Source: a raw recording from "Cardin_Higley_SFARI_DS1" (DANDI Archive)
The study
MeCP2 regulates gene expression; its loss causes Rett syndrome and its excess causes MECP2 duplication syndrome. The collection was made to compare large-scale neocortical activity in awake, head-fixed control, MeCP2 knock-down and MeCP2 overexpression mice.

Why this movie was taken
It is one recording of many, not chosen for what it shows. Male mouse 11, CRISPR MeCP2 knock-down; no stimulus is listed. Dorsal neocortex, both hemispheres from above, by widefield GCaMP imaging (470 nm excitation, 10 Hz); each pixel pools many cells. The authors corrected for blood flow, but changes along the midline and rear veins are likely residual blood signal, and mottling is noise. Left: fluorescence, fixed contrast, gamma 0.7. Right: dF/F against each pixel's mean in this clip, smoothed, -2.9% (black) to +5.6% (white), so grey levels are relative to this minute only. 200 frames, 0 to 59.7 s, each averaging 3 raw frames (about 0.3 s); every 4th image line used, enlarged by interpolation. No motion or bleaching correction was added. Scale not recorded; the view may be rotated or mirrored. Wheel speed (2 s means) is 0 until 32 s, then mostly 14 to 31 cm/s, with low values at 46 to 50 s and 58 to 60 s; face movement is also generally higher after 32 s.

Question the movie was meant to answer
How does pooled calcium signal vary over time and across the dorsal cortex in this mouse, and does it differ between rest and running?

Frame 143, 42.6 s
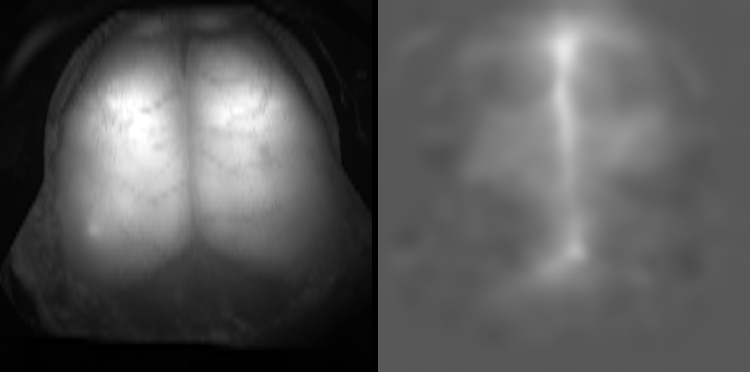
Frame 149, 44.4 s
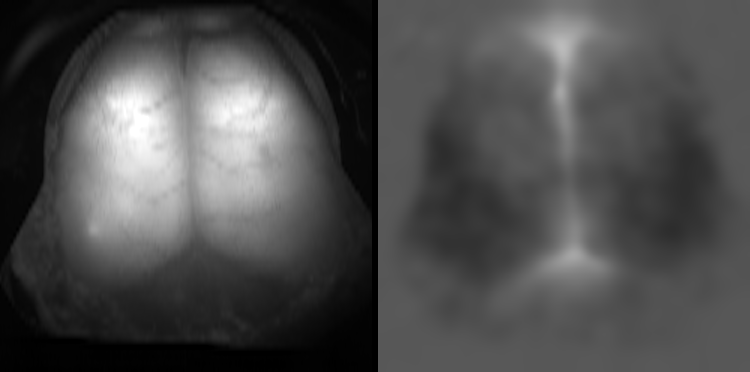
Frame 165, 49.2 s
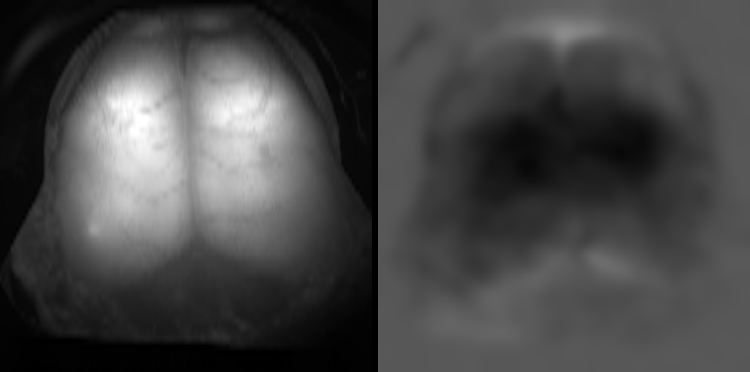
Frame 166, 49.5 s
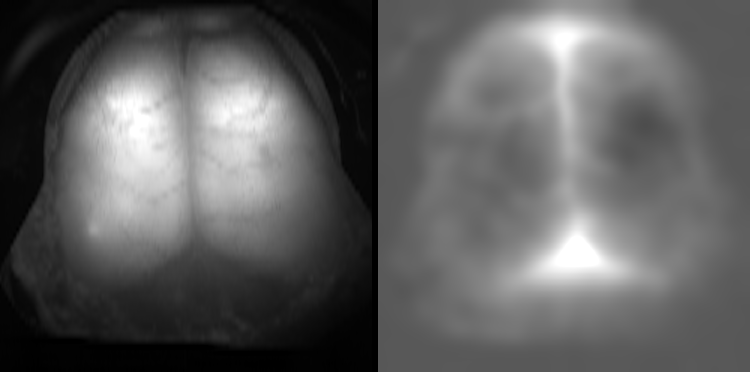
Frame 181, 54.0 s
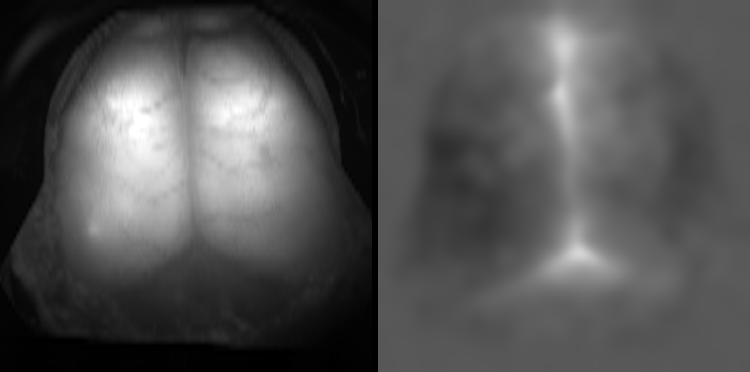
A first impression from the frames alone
Limb areas fall below every earlier resting level when running slows. Seen: both patches drop from near their mean at 46.5 s to the bottom of the display range by 47.7 s, as compact, slightly oblique foci in about the territory that led at 33.9 s. They are darker than at any moment of the 32 s of rest. A shallower version returns at 59.4-59.7 s during the second slowdown. Losing paw input should only return the patches to their resting level, so the undershoot needs something more. Inference: inhibition or adaptation after running, a stop-related suppression signal, or delayed local blood volume. The focal shape and near overlap with the running patches favour a local process. The middle of the sinus darkens with them and the low merges across the midline by 49.2 s, so a vascular share is open.

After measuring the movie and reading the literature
Limb cortex dims sharply when this mouse slows
In one mouse, matching areas on both sides of the brain, probably serving the limbs, dimmed at 7 of 9 slowings of its running, and at 1 of the 2 slowings that could be compared with earlier rest they went slightly below the resting level, which may reflect blood flow or a shifting baseline as much as quieter nerve cells.

What cannot be settled comes first. Deciding whether limb cortex is actively suppressed after running needs a calcium-independent channel and many stops aligned to fine wheel speed. Neither is available. The wheel is known to 2 s, and this clip holds two slowings, only one of which shows the effect.

Running engages the cortex serving the limbs. In this mouse two mirror-image patches, probably limb sensorimotor cortex, brighten most at run onset and dim at slowing. Across its two recordings patch contrast fell to -1% or lower at 7 of 9 slowings: 2 of 2 here and 5 of 7 in the second movie. It did so at 0 of 8 slowings in the two recordings labelled mouse 101, one knock-down and one control. The claim is therefore about mouse 11, not about a genotype or mice generally.

The first reader's description of 46.5-49.2 s holds. Both patches fall by about 2.5% in two frames, reach the display floor, and rebound within 0.6 s. With boxes set only by run onset, the stop averages -2.51% against a darkest equal stretch of rest of -1.87%. Motion, splicing and saturation do not explain this, and the raw-intensity panel agrees.

Several measurements weaken the claim that this is a local fall below rest. The second slowing does not go below rest. Two of six surround references, both on the left, remove the excess, and those left areas also dipped below their own resting minima. Rest drifted and contained paired dimming of the same shape. The anterior sinus had shifted by about 4% since rest. A regression on surround and sinus fitted to rest removes the excess, but other fits keep it, so that test is inconclusive. In the second movie patches stay dark throughout a stop of about 7.5 s, more like a level held during immobility than a rebound.

The drop is best read as lost running drive. The further 0.6% is more likely a baseline or residual blood offset than a dedicated signal; adaptation of nerve cells remains possible. The reader's premise that lost input can only restore rest assumes a fixed baseline, which the resting drift contradicts.

The record reports no results. The nearest paper opened, PMC10120783, finds cortex below rest at motorised stopping but not at spontaneous stopping. A voltage study gives limb motor cortex a biphasic response to running and reports slow blood-volume change. What is left as new is one focal, self-paced instance with its cause unresolved.

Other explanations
1. Neural adaptation or after-suppression of limb cortex (0.2 as main source of the excess). For: bilateral, near the running focus; patches already at about -0.7 at 45 s while the 44-46 s bin reads 24 cm/s; a biphasic running filter in limb motor cortex is published. Against: 1 of 2 slowings; rec_16170848 shows no clear return in a stop of about 7.5 s (patch minus surround -1.35, -1.79, -1.43, -1.34).
2. Dedicated stop signal (0.05). For: onset at slowing. Against: trough is held for seconds; wheel timing is known only to 2 s.
3. Residual blood volume or imperfect correction (0.35 as main source). For: sinus shift, middle-sinus correlation 0.91 with patches overall, rest-fitted regression. Against: speed; other regression fits.
4. Reference problem: arousal-raised or drifting rest, or an unseen bout before 0 s (0.3; overlaps with 3). For: resting drift and paired dimming at 3-6 s. Against: stop lies below the darkest 2.4 s of rest.
5. Motion, bleaching, splice, display or processing artefact (under 0.05). Display clipping makes the trough shallower, not deeper. Three-frame averaging and 5 px smoothing blur timing and edges but cannot create a 2-s drop also present in the raw-intensity panel. dF/F against the clip mean moves the zero but not stop-minus-rest. The authors' blood correction could create or enlarge the offset (rival 3). The one-minute excerpt hides what preceded 0 s and allows one clear stop.
6. MeCP2 effect: not assessable; knock-down mouse 101 lacks the focal pattern.

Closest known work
NEAREST: PMC10120783 (opened, passages read). Widefield GCaMP6f, 405 nm corrected, head-fixed. Same: S1 nodes most active in steady walk; when a MOTORISED treadmill stops, activation drops below rest, with inhibition offered as a possible reason. Differs: cortex-wide, largest in peripheral nodes (post-stop in lateral M1 and medial M2); at SPONTANEOUS stopping, the case nearer this movie, activity stayed raised. Left as new here: one focal, bilateral, self-paced instance, cause unresolved.
PMC5883328 (opened): widefield voltage. Same: limb motor cortex rises with running, with a biphasic filter whose late phase is beyond 10 s. Differs: bout onsets, not stops. Reports slow widespread blood-volume rise with running, supporting the vascular rival.
PMC12119086 (opened): GFP alone changes about 1% at locomotion onset in V1 two-photon data, similar in size to this 0.6%; different area and method.
PMC10645427 (opened): widefield imaging with running; passages read do not address stops.
PMC10278990 and PMC6565743: abstracts only, not opened; somatosensory activity rises with running.

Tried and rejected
Motion, splicing, raw saturation and general illumination change were rejected. A purely global dimming was rejected on average-surround subtraction, but two of six single references do not support a local excess. Circular patch placement was tested with run-onset boxes and did not change the result. Regression on surround and sinus was tried nine ways and gave conflicting answers, so no single fit is used as proof. An automatic patch search in rec_16170848 hit its search edge; its numbers were discarded. Patch positions in mouse 101 were set by analogy and show no paired foci, so misplacement could hide a small effect. The search limit was reached before a last MeCP2 and arousal query.

